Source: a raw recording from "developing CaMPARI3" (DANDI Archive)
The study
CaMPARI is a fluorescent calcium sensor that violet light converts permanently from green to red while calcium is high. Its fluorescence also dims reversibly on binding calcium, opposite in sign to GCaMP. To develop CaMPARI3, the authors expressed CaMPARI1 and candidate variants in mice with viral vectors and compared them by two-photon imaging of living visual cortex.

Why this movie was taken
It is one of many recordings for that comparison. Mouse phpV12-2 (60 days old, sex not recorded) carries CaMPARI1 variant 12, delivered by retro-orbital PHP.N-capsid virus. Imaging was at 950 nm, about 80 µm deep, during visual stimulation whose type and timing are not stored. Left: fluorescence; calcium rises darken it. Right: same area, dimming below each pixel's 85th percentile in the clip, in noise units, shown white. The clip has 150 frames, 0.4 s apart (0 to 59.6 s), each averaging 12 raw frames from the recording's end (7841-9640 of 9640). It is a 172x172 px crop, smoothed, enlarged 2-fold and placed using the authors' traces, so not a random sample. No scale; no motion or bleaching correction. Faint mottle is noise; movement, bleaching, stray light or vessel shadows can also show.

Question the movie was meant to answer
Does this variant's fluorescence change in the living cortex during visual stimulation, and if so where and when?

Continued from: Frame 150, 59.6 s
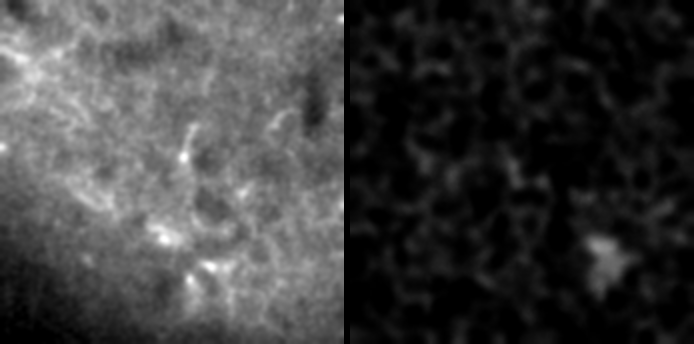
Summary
Spikes and synaptic input let calcium into cortical neurons. Variant 12 binds it and dims, then brightens as pumps and exchangers lower calcium. Here two neighbouring somata, little more than one soma diameter apart, showed repeated, local dimming that probably reports bursts of spikes. The lower neuron responded at 0–5 s, at about 8–14 s (two peaks, the second starting when the first was only half cleared), at 32–38 s including a slow tail, and at 40–46.4 s (two peaks). The upper neuron responded at 16–21 s and 24–28 s, dimmed faintly near 52 s, and rose again from about 56.4 s to the end of the clip, on the same site.

Dimming usually halved one to two seconds after its peak, but remnants could last three to five seconds; slow calcium unbinding, known for CaMPARI1 (PMC6202339), may contribute. The neuropil also dimmed across the whole field by roughly 1–3%, with minima within 0.4 s of all eight completed somatic peaks, and with further dips near 29, 52 and 56.8 s. The tissue did not shift measurably and dimmed in proportion to its brightness, so shared synaptic calcium is a good candidate. Small axial movement, brightness or blood-flow changes are not excluded.

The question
Partly. Variant 12's fluorescence clearly changes in living cortex: it dims and recovers repeatedly at one soma (0–5, 8–14, 32–38 and 40–46.4 s) and at its neighbour (16–21 and 24–28 s). The final rise at 59.6 s is cut off before recovery. Soma-confined, out-of-step signals far larger than the neuropil's favour calcium over bleaching, drift or field-wide change. The 18.8, 33.6 and 43.6 s frames show this best. The stimulus times are missing, so the movie cannot prove that vision caused these responses. However, field-wide dimming recurs on an 8 s rhythm, starting near 8, 16, 24, 32, 40 and 56 s, and several other recordings of the dataset carry an 8 s component at a roughly similar phase. A fixed stimulus schedule would produce that. One clip cannot rank variants, and a crop placed on the authors' traces cannot tell how common responders are.

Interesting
1. The two neurons take turns in blocks of about two 8 s cycles: lower (0–14 s), upper (16–28 s), lower (32–46 s), then upper (from about 56 s). Cells that prefer different orientations, shown a series of grating directions, would behave this way. Related CaMPARI work used gratings in eight directions (PMC6202339), and neighbouring mouse V1 cells often differ in preference (PMC5078743). Confidence in separate activity is high, in the 8 s rhythm moderate, in orientation tuning low. Test by aligning the full recordings to logged stimuli, with blank trials.

2. The neuropil dips even when neither soma responds strongly (29 and 56.8 s). In other work, V1 neuropil responses to gratings were more reliable than those of nearby somata and coherent over at least 200 µm (PMC5519560). Confidence in the dips is high, in neuropil calcium as their cause moderate. Test with a calcium-insensitive reference fluorophore and several focal planes.

3. The lower neuron dims as a ring with one repeatedly dominant pole (32.8 s), whereas the upper one looks filled (20.0 s), although its resting sensor also outlines a darker centre. Focal depth, nuclear exclusion, uneven cytoplasm or smoothing may explain this, rather than different calcium. Confidence in the cause is low. Test with z-stacks and a nuclear marker.

4. Some rises have a weak lead-in (16.4–18.0 s, 56.8–58.4 s) or reload before full recovery (10.4 and 42.8 s). Firing may build up, or calcium may sum across bursts. Confidence is moderate for the time course, low for spike patterns. Test with simultaneous cell-attached recording.

